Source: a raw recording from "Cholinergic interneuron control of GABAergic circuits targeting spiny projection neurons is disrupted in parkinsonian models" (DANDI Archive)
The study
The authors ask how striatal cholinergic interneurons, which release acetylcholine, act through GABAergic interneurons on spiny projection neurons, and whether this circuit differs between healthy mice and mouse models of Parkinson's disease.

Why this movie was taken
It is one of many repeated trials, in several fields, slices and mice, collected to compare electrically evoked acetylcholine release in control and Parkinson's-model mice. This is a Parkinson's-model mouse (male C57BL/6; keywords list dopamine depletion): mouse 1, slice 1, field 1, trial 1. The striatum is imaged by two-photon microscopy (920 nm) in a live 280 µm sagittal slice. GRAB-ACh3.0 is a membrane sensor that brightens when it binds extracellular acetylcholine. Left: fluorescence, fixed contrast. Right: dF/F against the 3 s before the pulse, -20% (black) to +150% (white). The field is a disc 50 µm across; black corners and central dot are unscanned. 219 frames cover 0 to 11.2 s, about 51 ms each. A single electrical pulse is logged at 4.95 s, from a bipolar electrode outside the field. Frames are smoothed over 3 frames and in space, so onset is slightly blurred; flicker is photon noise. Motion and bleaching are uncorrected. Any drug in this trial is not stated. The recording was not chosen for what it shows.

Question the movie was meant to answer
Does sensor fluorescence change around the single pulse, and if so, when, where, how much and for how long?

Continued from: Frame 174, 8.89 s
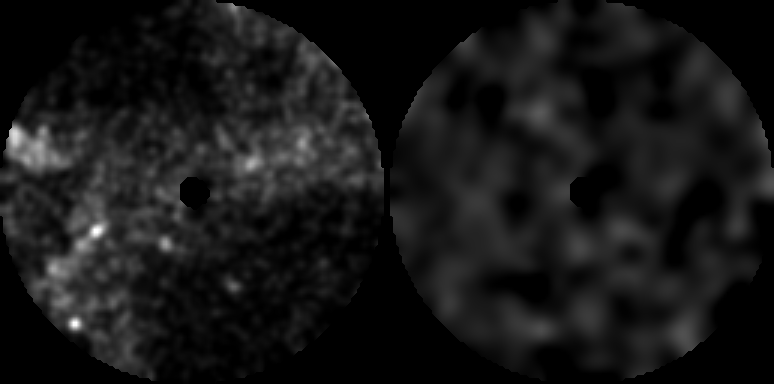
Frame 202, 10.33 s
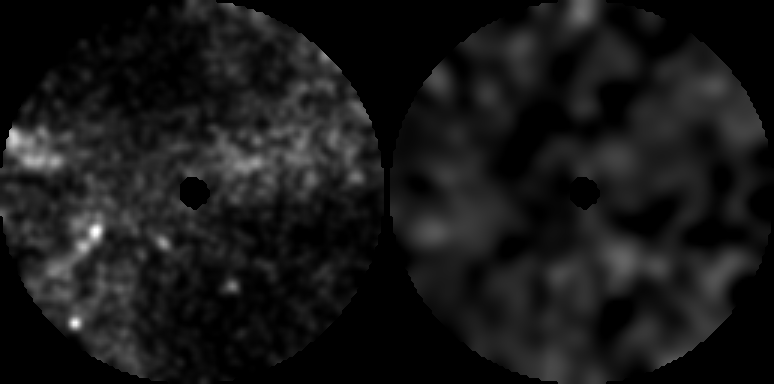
The striatal neuropil remains at rest from 3.9 to 5.4 s after the pulse, with no further acetylcholine release that the sensor can resolve. Over the dim neuropil below and beside the centre, rounded spots reach roughly 40-50% dF/F, but they lie in different places at 9.35, 9.61 and 10.07 s and match no brightening structure, so photon noise remains the likeliest cause. A stronger spot at the field's rim reaches about 120% at 9.61-9.66 s and is nearly gone by 9.71 s. The evoked signal took over 0.2 s to halve, so acetylcholine leaving the sensor should not vanish this fast; noise at the rim explains it better. The sensor-rich band, beads and edge patch hold steady, and the short process near the centre again only flickers.

These spots help with the pocket that held near 110% through 5.34 s. Resting spots can be as bright but last only a frame or two, whereas the pocket stayed high for about 0.3 s while the surrounding dim area also cleared slowly. It was probably real residual signal enlarged by noise.

The cholinergic axons have produced only one resolvable field-wide transient in 10.3 s, and it coincided with the pulse, which argues strongly against a chance spontaneous burst.

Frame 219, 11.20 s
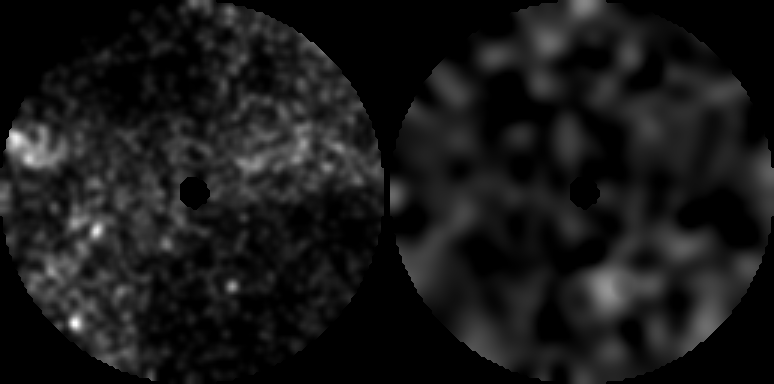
The striatal neuropil stays at rest to the end of the recording, 6.25 s after the pulse, and its cholinergic axons release no further acetylcholine that the sensor can resolve. The spots over dim neuropil at 10.33 and 10.63 s are gone within about 0.15 s. A stronger one below the centre reaches roughly 70-80% dF/F at 11.20 s, but no distinct structure appears with it. The whole final frame is grainier, probably because smoothing has no following frame to average, so noise explains it best. The sensor-rich band, beads and edge patch keep their places, and the field stays about 3% below its pre-pulse level, probably from slight bleaching.

Overall, one pulse evoked one broad transient, rising within about two frames to about 80% on average and 70-140% in responding neuropil, halving in a little over 0.2 s and mostly gone by 0.7 s. Its patchiness largely follows sensor density; dim areas respond too and clear more slowly. In other striatal slices, inhibiting acetylcholinesterase lengthens the GRAB-ACh3.0 decay after a single pulse (PMC13449880), so this brevity suggests that the enzyme was working, though that was not tested here. Whether dopamine loss changed release or clearance needs the control mice and repeated trials.

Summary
Striatal cholinergic axons release acetylcholine from many varicosities. Acetylcholinesterase and diffusion remove it, and GRAB-ACh3.0 reports how much reaches the sensor-bearing membrane. From 0 to about 4.8 s, the neuropil showed only noise-like flicker and a slight early settling of about 4%, with no synchronous release. A weak rise at 4.88 s, probably evoked signal blurred backward by smoothing, became clear at 4.93 s. By 5.03 s the field averaged about 80% above baseline, with the sensor-rich band and much of the surrounding neuropil at roughly 70-140% dF/F, while the edge patch and brightest bead gained only about 10-15%. Dim areas looked unresponsive mainly because dF/F is damped there; their own fluorescence rose about 55-75%. The centre led, as it does in other fields of this study, so scan order explains this better than spread. Loss outweighed new binding by 5.14 s. The signal had nearly halved by 5.24 s, averaged about 11% by 5.60 s and about 1% by 6.01 s. It fell without a moving front, as expected if acetylcholine was cleared throughout the tissue, though the dim areas lagged, halving in about 0.4 s. The axons then showed no rebound, second release or resolvable pause through 11.20 s. A lasting offset of about -3%, shared by beads and edge patch, is probably bleaching.

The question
Yes: sensor fluorescence changes around the pulse, and the movie answers this clearly for presence, approximate size and duration. The quiet frame at 4.62 s, the rise at 4.93-5.03 s, the decline at 5.14-5.60 s and the quiet end at 11.20 s show it. The increase is field-wide and strongest along the sensor-rich band, averages about 80% at its peak, halves in a little over 0.2 s and is mostly gone by 0.7 s. Exact latency and origin are answered only partly, because smoothing and scan order blur onset. Local peaks are uncertain where the display saturates or baseline is dim. Two control recordings from other mice also rose and recovered, with field peaks of about 20% and 70% and halving in about 0.2 s, but so few trials cannot show whether the Parkinson's model altered release or clearance.

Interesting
1. The brightest bead and the edge patch stay bright but barely respond. They may contain internal sensor or autofluorescence, or membrane reached by little acetylcholine. I am fairly sure the response is weak, but unsure why. Saturating acetylcholine, a sensor-free slice and spectral imaging could separate these.

2. The dim areas, and a pocket within one of them that held near 110% through 5.34 s, lost their signal more slowly than the bright neuropil. Cell bodies or fibre bundles could hinder diffusion or hold less acetylcholinesterase; stray light or noise on a low baseline could contribute. I am moderately sure of the lag and unsure of its cause. Averaging aligned trials, with cell bodies and axon bundles labelled, would test it. The bright spot in the band cannot settle local release, because it hits the raw display's ceiling at the peak.

3. No second release follows the transient, and the only dip is the small lasting offset that acetylcholine-insensitive structures share. Either the axons did not pause, or resting acetylcholine occupied too little sensor to reveal a pause. I am fairly sure no large dip occurred, but unsure about firing. Simultaneous cell-attached recordings, with a muscarinic antagonist to measure resting sensor occupancy, could distinguish these.

